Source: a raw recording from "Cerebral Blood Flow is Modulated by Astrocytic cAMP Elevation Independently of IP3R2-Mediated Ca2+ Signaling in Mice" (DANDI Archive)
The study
The authors ask whether a rise in astrocyte cAMP changes the diameter of brain blood vessels in mice, and whether this needs calcium release through the IP3 receptor type 2. bPAC, a bacterial enzyme that makes cAMP under blue light, was expressed in cortical astrocytes by AAV. The collection includes control mice, IP3R2 knockouts, startle and whisker stimulation.

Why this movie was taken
It is one of several one-photon recordings of bPAC and control mice given blue-light pulses of different lengths; it was not chosen for what it shows. Female C57BL/6j mouse, 11 weeks, ketamine-xylazine anaesthesia; somatosensory cortex from above. Left: fluorescence of Pink Flamindo in astrocytes (560 nm excitation), brighter when cAMP rises; vessels are dark, single cells are not resolved. Right: smoothed change from the first 18 s (mid-grey none, white brighter, black dimmer; limits ±31.4%). Blue light is on from 18.9 to 19.9 s; the even flash then is light leaking into the camera. The clip runs 0 to 119.2 s, 150 frames about 0.8 s apart, each averaging 4 raw frames (231-830 of 1600). Contrast is fixed. Motion and bleaching are uncorrected; blood volume, movement and bleaching also change brightness. Spatial scale not recorded; view may be rotated or mirrored.

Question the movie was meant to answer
Does the astrocyte cAMP signal change after a 1 s blue-light pulse, and if so when, where and for how long?

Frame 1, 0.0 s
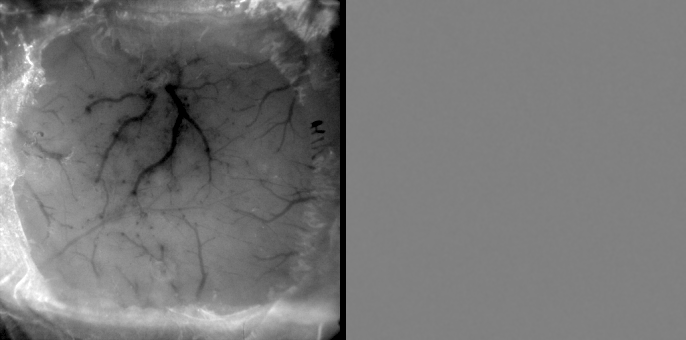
Astrocytes in the somatosensory cortex are at rest here, before any blue light. The change map is almost even mid-grey across the window, so Pink Flamindo is close to its own 18 s average everywhere; one frame shows no local departure from that average, but not how high cAMP is or whether it is steady.

Astrocytes tile the cortex with fine processes and wrap its vessels with endfeet. Their pooled sensor signal forms the diffuse glow between the vessels. Pial vessels branch over the surface, and some end in dark spots, probably where they dive into the tissue. They look dark because blood carries no sensor and haemoglobin absorbs the light, so a change in blood volume could also alter brightness.

Normally, astrocyte adenylyl cyclases make cAMP when receptors such as those for noradrenaline are activated, and phosphodiesterases break it down. Xylazine suppresses noradrenaline release, so this natural drive is probably low. bPAC bypasses the receptors by making cAMP directly under blue light. If these astrocytes express it, which the frame cannot show, a 1 s pulse should raise cAMP, with the decay set by bPAC switching off and by cAMP clearance. The test is whether the sensor brightens after the pulse, where, and for how long, and whether vessel calibre changes too.

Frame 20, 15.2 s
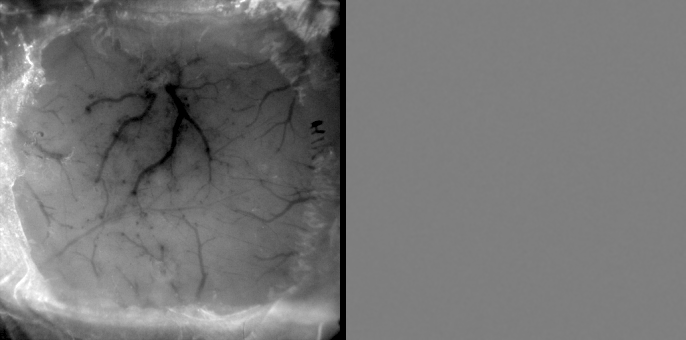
The astrocytes' pooled cAMP signal holds steady through these 15 s of darkness to blue light. The change map stays almost even mid-grey, with no patch, wave or vessel-shaped pattern emerging; every region stays within about half a percent of its average and moves together, which supports steady cAMP at least for the population average. Small or opposing changes in single astrocytes would be lost in this view.

Steady cAMP means that synthesis and breakdown by phosphodiesterases are probably in balance. The 560 nm imaging light is not driving a visible rise either, as expected because bPAC's flavin absorbs blue light, although this frame still cannot show whether bPAC is present. The pial vessels keep the same course and apparent width, so no large change in blood volume is disturbing the signal. The whole view, including tissue beyond the cortex, dims by about 0.4%, probably through bleaching or lamp drift. That is too little to hide a response of several percent, but enough to matter if it continues.

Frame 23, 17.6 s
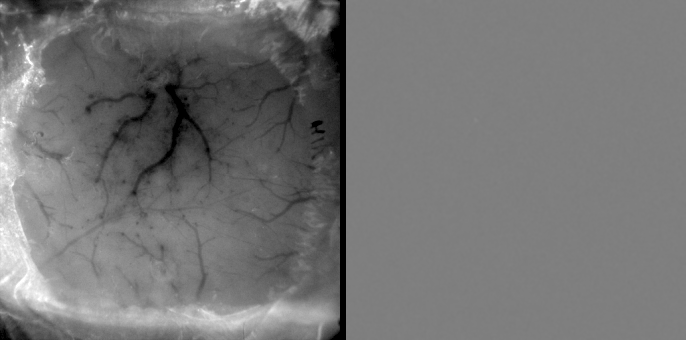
The astrocytes' pooled cAMP signal stays at rest through the last frames before the pulse, with no visible change: the Pink Flamindo map remains evenly mid-grey and the pial vessels keep their course and apparent width. No spontaneous cAMP rise is therefore under way about 1 s before blue light, so a later sustained brightening could not simply be the continuation of a trend already visible here.

On a scale of ±31%, a drift of under a percent from bleaching is hard to see, and it could add up over the rest of the recording. A small, slow dimming after the pulse should not be read as falling cAMP without that caution.

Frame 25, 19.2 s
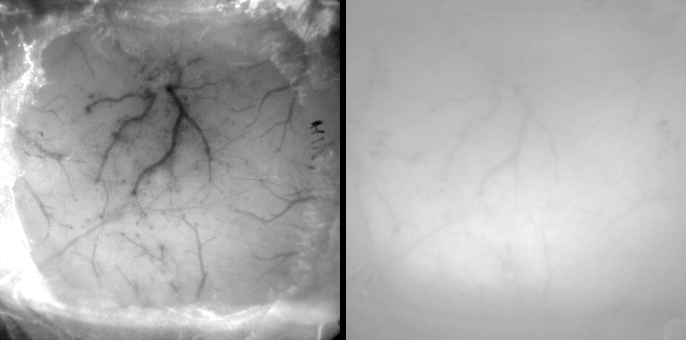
Astrocytes in the exposed cortex are probably already making cAMP, because this frame, averaged over most of a second of blue light, brightens more than leaked light alone should. Leak explains nearly all of the sudden rise at the far corner beyond the cortex. In another recording of this mouse, the brightness lost when a longer pulse ended puts the leak at roughly 7-10%. Here the cortex around the main pial trunk rises about 15% and the strongest region, away from the trunk, about 24%. Around half or slightly more of the rise in exposed cortex is therefore a tissue response.

Such speed is plausible: in neurons, bPAC-driven cAMP currents peaked 1.2 s after the start of a brief flash [PMC8522238]. Pink Flamindo is built on mApple, however, and other mApple-based sensors brighten directly under blue light [PMC11095934], so part of the rise could bypass cAMP. Pink Flamindo without bPAC increased little under blue light in HeLa cells [PMC5544736].

Both leak and response are weaker around the main trunk, so astrocytes there probably receive less blue light. The vessels brighten least, as expected for blood without sensor, and show no clear change in calibre.

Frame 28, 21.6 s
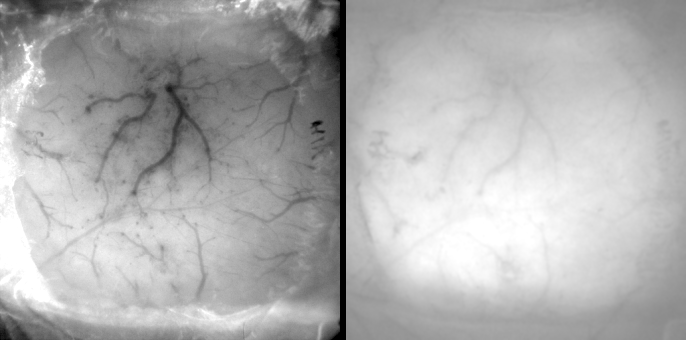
The astrocytes have probably raised cAMP across the exposed cortex and are still raising the signal slightly. Pink Flamindo brightening outlasts the blue light and gains about one percentage point between 20.8 and 21.6 s, so leaked light cannot explain it. Most of the rise was already present in the first frames after the pulse. At 21.6 s it is about 18% around the main pial trunk and 29% in the strongest region, and much weaker beyond the cortex margin, as expected for sensor-bearing tissue. The late climb fits an enzyme that stays active for seconds after light: in oocytes, bPAC's activity falls with a time constant of about 10 s [PMC8522238].

The strongest rise overlaps the region where the pulse was brightest, so more blue light may have reached those cells; more bPAC or more sensor relative to background could also contribute. Direct sensor photoactivation is a weaker explanation for a signal that persists: in the related R-GECO1 it decays with a half-life of about 1 s or less [PMC3586699], and a control mouse of this dataset given a shorter, 0.2 s pulse showed the leak and then returned to baseline.

Pial vessels brighten less and the measurable branches keep their width. The darkest trunk looks thinner only because brighter tissue lifts it off the black limit of the display.

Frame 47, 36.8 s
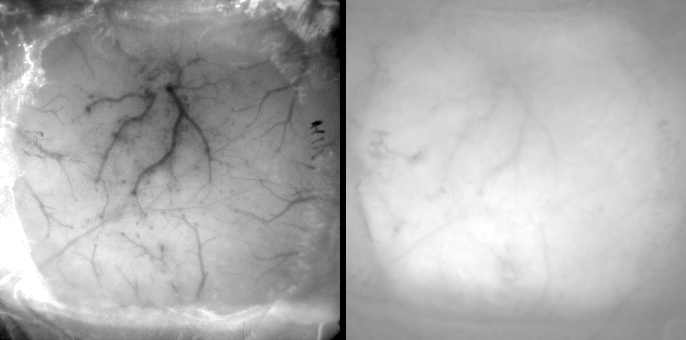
The astrocytes' cAMP is probably staying high, with slow clearance now overtaking synthesis. Pink Flamindo forms a broad plateau from about 22 to 30 s, highest near 26 s, then fades slightly and gradually across the cortex. At 36.8 s, nearly 17 s after the light went off, it still holds about 95% of its peak in the strongest region and 91% around the main pial trunk. bPAC activity probably outlasts the light by seconds to tens of seconds, while phosphodiesterases remove cAMP.

A sensor near its ceiling probably flattens the peak and hides the early decline in cAMP. In the same mouse, a 3 s pulse produced a longer response but no clearly higher one, as a ceiling predicts. If so, the height of the plateau says little about how much cAMP each area made, and local differences in height may reflect sensor level against background. Bleaching may add slightly to the fading.

The response keeps its shape, with no travelling wave or spreading edge, as expected if cells respond where light reaches them rather than relaying a signal. The pial branches show no clear change in width.

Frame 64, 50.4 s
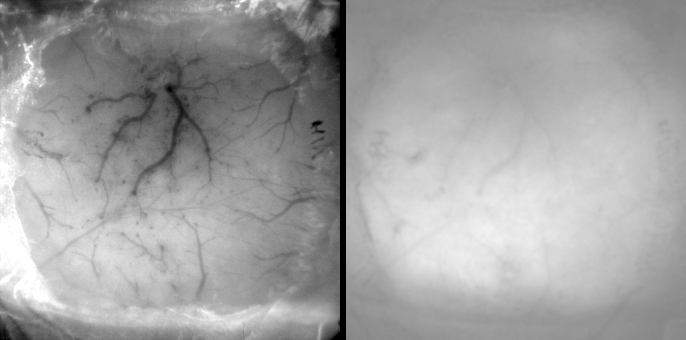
The astrocytes are probably clearing cAMP well faster than they make it. Pink Flamindo fades steadily across the exposed cortex and clearly more than in the preceding 15 s, yet remains far above baseline about 30 s after the light went off. This fits bPAC activity running down while phosphodiesterases keep degrading cAMP. If the sensor was near its ceiling earlier, the signal would have lagged behind the first part of the decline and would speed up on leaving it.

The response no longer keeps the same shape. Cortex around the main pial trunk has lost about a third of its peak, whereas the strongest region has lost less than a fifth. The leaked blue light was weaker around the trunk in other recordings from this set-up, including one from a control mouse, so those astrocytes probably received a smaller dose, made less cAMP and left the sensor's ceiling sooner. No relay between cells is needed.

Bleaching alone should not produce this speed-up. Increased blood volume near the trunk could add to the local dimming by absorbing light, but the measurable pial branches show no clear widening, and smaller changes or deeper vessels would escape this view.

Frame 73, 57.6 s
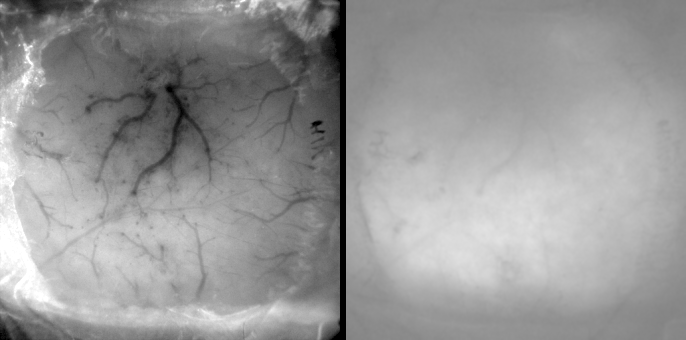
The astrocytes are probably still lowering cAMP, as breakdown by phosphodiesterases outpaces the remaining synthesis. Pink Flamindo dims steadily across the exposed cortex over these 7 s. Around the main pial trunk it passes the halfway point, with about 45-50% of its peak left, while the strongest region keeps about 70% almost 38 s after the light went off.

The bright part of the response draws back from the trunk toward that region. This need not be a signal passing between cells: astrocytes clearing cAMP independently from different starting levels would produce the same retreat, with those given less blue light finishing first. The graded timing fits this, because areas with weaker leaked blue light in this mouse reach half-signal earlier. A sensor near its ceiling would also have delayed visible decline longest where cAMP was highest.

The pial vessels' faint imprint on the map weakens as the surrounding tissue dims, and no new dark borders flank them, so marked dilation is unlikely. More blood in unresolved vessels could still deepen the dimming near the trunk, and bleaching may add a little, so sensor brightness alone cannot give the exact clearance rate.

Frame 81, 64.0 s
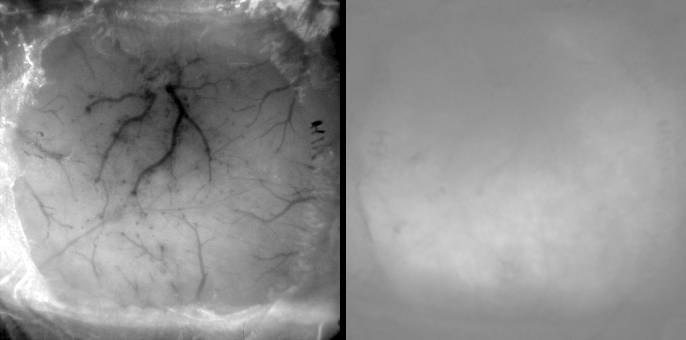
The astrocytes are probably still clearing cAMP, and now the region with the strongest response is losing signal clearly too. Pink Flamindo dims gradually, without a step. The largest absolute drop lies in the still-raised region, which falls from about 70% to 56% of its peak, but cortex around the main pial trunk loses the larger share of what it had left, falling from about 44% to 29%. The two areas therefore do not fade at one common fractional rate; they look like similar declines started at different times. That fits a larger cAMP load away from the trunk holding its sensor near the ceiling for longer. Bleaching alone would dim the tissue more evenly.

About 44 s after the light went off, the raised region is still well above baseline. Its fine mottling persists as it fades, probably reflecting uneven sensor or bPAC expression rather than resolved cells. The pial branches show no clear change in width.

A net fall does not tell how far synthesis lies below breakdown: if phosphodiesterases act quickly, cAMP could simply follow slowly declining bPAC activity, with synthesis only just behind.

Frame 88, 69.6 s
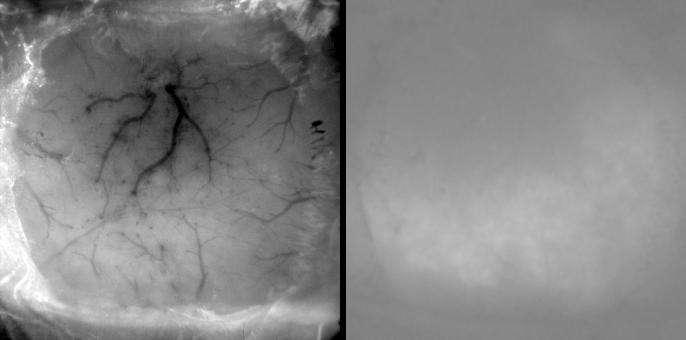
The astrocytes are probably still returning toward resting cAMP, and the strongest region is now in its fastest decline. There Pink Flamindo falls by about 0.8 percentage points per second, to roughly 42% of its peak about 50 s after the light went off. In oocytes, bPAC's activity decays in darkness with a time constant of about 10 s [PMC8522238], so a signal this long suggests that something else slows the return: limited phosphodiesterase capacity, a high starting cAMP level that kept the sensor near its ceiling, or slow release of cAMP from the sensor. A decline that steepens late favours the first two over slow release alone, which should fall fastest at the start.

Cortex around the main pial trunk is also still fading, to about 17% of its peak. Tissue at the corner beyond the cortex has meanwhile slipped slightly below its own baseline, which points to a small bleaching or illumination drift under the whole response. The mottled patches fade in place, which again gives no sign of relay between cells, and the pial branches show no clear change in width.

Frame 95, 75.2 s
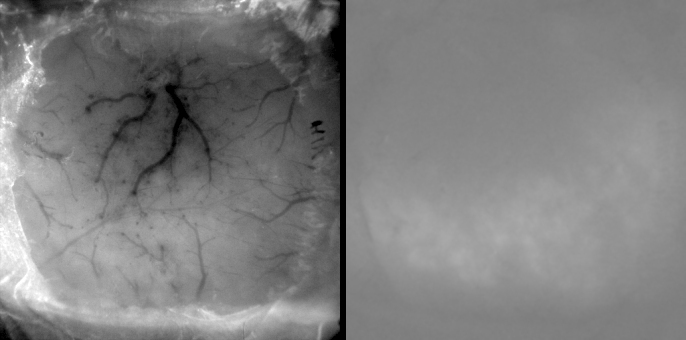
The astrocytes are probably continuing to clear cAMP, and the region with the strongest response is drawing closer to the rest. Over these 5.6 s Pink Flamindo there falls quickly, from about 42% to 26% of its peak, while cortex around the main pial trunk halves again, to under 10%. Clear signal remains about 55 s after the light went off. The same mottled patches dim in place, so each area is probably relaxing from its own starting level.

The strongest region is falling much faster now than in the 20 s after the pulse. A single slow exponential, whether from bPAC running down or from cAMP leaving the sensor, would do the opposite. A sensor released late from its ceiling, or phosphodiesterases working at full capacity until cAMP becomes low, would give this delayed, steep fall; the movie cannot tell these apart. Bleaching perhaps adds slightly.

The pial branches show no clear change in width, so a large calibre change is not accompanying this late clearance.

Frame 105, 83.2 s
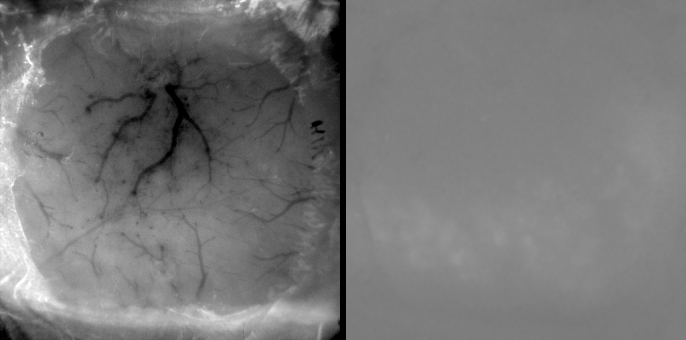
The astrocytes are probably nearing resting cAMP over most of the exposed cortex, with the slowest recovery now confined to scattered patches. Pink Flamindo fades smoothly over these 8 s, and the once-continuous raised region thins into faint mottles separated by dimmer tissue. It averages only about 10% of its peak. A broader glow also lingers near the lateral margin of the exposed cortex, where the peak was much lower. Some signal therefore outlasts the 1 s pulse by about 63 s.

The mottles sit where brighter ones already stood, so they are probably groups of astrocytes with more bPAC, slower cAMP breakdown or more sensor relative to background fluorescence, not newly activated cells. Scattered light from many cells had blurred them together, and they stand out as that shared glow fades. The marginal patch shows that a long response does not require a high peak; leaked blue light was strong there, which again points to light dose.

Cortex around the main pial trunk has now returned to within half a percent of baseline, about as close as slow drift allows us to judge. The pial branches show no clear change in width.

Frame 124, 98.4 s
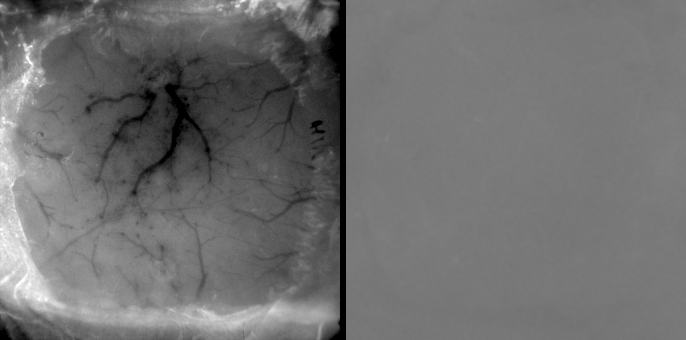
The astrocytes have probably brought cAMP close to its resting level, even in the patches that were slowest to recover. Over these 15 s the Pink Flamindo mottles and the glow near the lateral margin fade in place, the strongest mottles lasting longest, and by 98.4 s they barely stand out from the surrounding cortex. The local response therefore outlasts the 1 s pulse by roughly 75 s, with no second rise. Gradual loss without movement again fits each group of cells clearing cAMP from its own starting level.

The map now sits about 1-2% below baseline almost everywhere, including around the main pial trunk and beyond the cortex margin. This widespread dimming is more likely bleaching or drift in illumination than cAMP falling below rest: a control mouse that did not respond to its pulse dimmed by about the same amount over the same time. It could hide a small cAMP remainder, so the exact moment of full recovery is uncertain.

The pial branches show no clear change in width, so marked dilation is an unlikely cause of the dimming.

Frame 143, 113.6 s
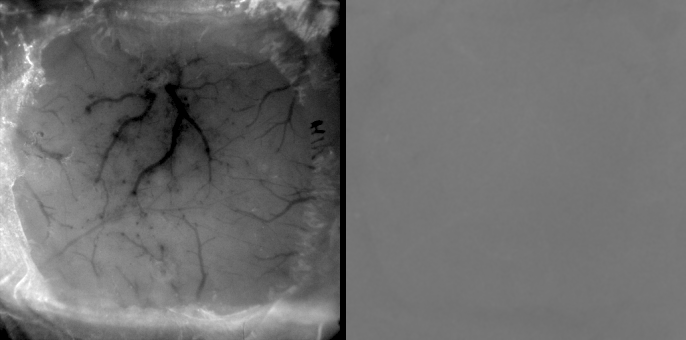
The astrocytes' pooled cAMP signal has probably settled near rest, with no visible new phase over these 15 s. The Pink Flamindo map stays almost even and slightly below baseline, and no second rise or wave appears up to about 94 s after the light went off. The last trace of the mottled pattern disappears in the first few seconds. A single transient fits a brief burst of bPAC activity followed by cAMP breakdown, without a self-renewing signal.

A few tiny specks and faint lines remain barely brighter than their surroundings. They follow vessels rather than the earlier mottles and hold steady instead of decaying, so they are not leftover cAMP. Blood has no sensor to bleach, so vessels losing slightly less light than the tissue around them is a likely explanation, with a slight tissue shift possible at the specks.

The offset below baseline deepens very slowly, by about half a percent, as continued bleaching or drift would do. It still prevents an exact recovery time. The pial branches keep their apparent width, though changes of a few percent could go unseen here.

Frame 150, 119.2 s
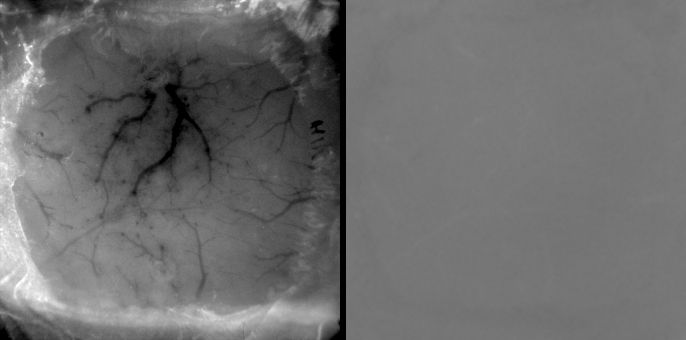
The astrocytes' pooled cAMP signal stays near rest to the end of the recording, about 99 s after the light went off. Pink Flamindo remains almost even and about 1.5-3% below baseline, without a second rise. The faint vessel-aligned lines stay in place as the offset persists, as expected if sensor-bearing tissue bleaches slightly more than blood-filled vessels. A non-responding control mouse ends at a similar offset.

Overall, the astrocytes gave one response: a rise mostly complete within about 2 s of light onset, a plateau highest near 26 s, then a delayed decline that reached half-signal at about 56 s around the main pial trunk and 67 s in the strongest region, with the last patches lost about 75 s after the pulse. There was no sign of relay. This fits bPAC making cAMP briefly and phosphodiesterases removing it, with the duration set mainly by local blue-light dose. Direct sensor photoactivation is unlikely to last so long, but a control given the same 1 s pulse would be needed to exclude it fully. The pial branches showed no clear width change, though changes of a few percent could be missed; the darkest trunk sits at the black limit of the display and cannot be judged.

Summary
Astrocytes set cAMP by balancing cyclases against phosphodiesterases; bPAC adds a light-driven source that bypasses receptors. For the first 18.9 s the astrocytes' pooled Pink Flamindo signal was steady. During the pulse at 18.9-19.9 s, about half of the brightening of the exposed cortex was leaked light and the rest was already a tissue response. The response outlasted the light, formed a plateau at about 22-30 s, highest near 26 s, and still held over 90% of its peak at 36.8 s, so the sensor was probably near its ceiling. It then fell faster. At 57.6 s about 45-50% of the peak remained around the main pial trunk and 70% in the strongest region. By 83.2 s the trunk area was at baseline and only scattered mottles and a patch near the lateral margin stood out; by 98.4 s they were barely distinguishable. No second rise followed up to 119.2 s. This fits bPAC activity running down while phosphodiesterases remove cAMP, each area on its own timetable without visible relay. The final offset of 1.5-3% below baseline is probably bleaching or drift, and a non-responding control mouse shows a similar one. Pial branches showed no clear width change, though changes of a few percent could be missed and the darkest trunk could not be judged.

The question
Yes: the astrocyte sensor signal rises after the 1 s pulse. Flat frames at 0-17.6 s and the bright frame at 21.6 s show this. The onset is partly masked by leak, but most of the rise is complete within about 2 s of light onset. It spans the exposed cortex, about 19% at peak around the main trunk and 30% in the strongest region away from it. It falls to half at about 56 s and 67 s respectively (36 and 47 s after the pulse), to a tenth at about 74 s and 83 s, and the last patches fade by about 98 s. Duration is clear to within the limits set by slow drift. The movie alone cannot prove that bPAC-made cAMP is the cause. A control mouse given 0.2 s of light returned to baseline at once, and photoactivation of a related sensor lasts about a second [PMC3586699], but a control with the same 1 s pulse is still needed.

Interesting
1. Astrocytes around the main trunk recover sooner. Blue-light dose probably explains most of this: across the cortex, the time to half-signal follows the local leaked blue light measured in another recording of this mouse much better than it follows peak height, and the control mouse shows a similar light gradient. A patch near the lateral margin has a low peak but a long response, as this predicts. The correlation is strong; that leak measures dose is an assumption. Evening out the illumination, or reversing its gradient, should reverse the order of recovery.

2. Late signal persists in mottled patches (83.2 s). These could be groups of astrocytes with more bPAC or slower breakdown. I am fairly sure they are tissue signal, because they fade in place and vanish, but not that they are cells. Two-photon imaging of the same patches, followed by staining for bPAC and phosphodiesterases, would test this.

3. The signal holds a plateau, falls fastest only at about 50-70 s, and outlasts the roughly 10 s decay of bPAC reported in oocytes [PMC8522238]. In the same mouse, a 3 s pulse lengthened the response by about 15-18 s without clearly raising its peak. A sensor near its ceiling, breakdown at full capacity, or both would do this. The shape is secure, the mechanism a guess. A lower-affinity sensor, more pulse lengths and phosphodiesterase inhibition could tell them apart.

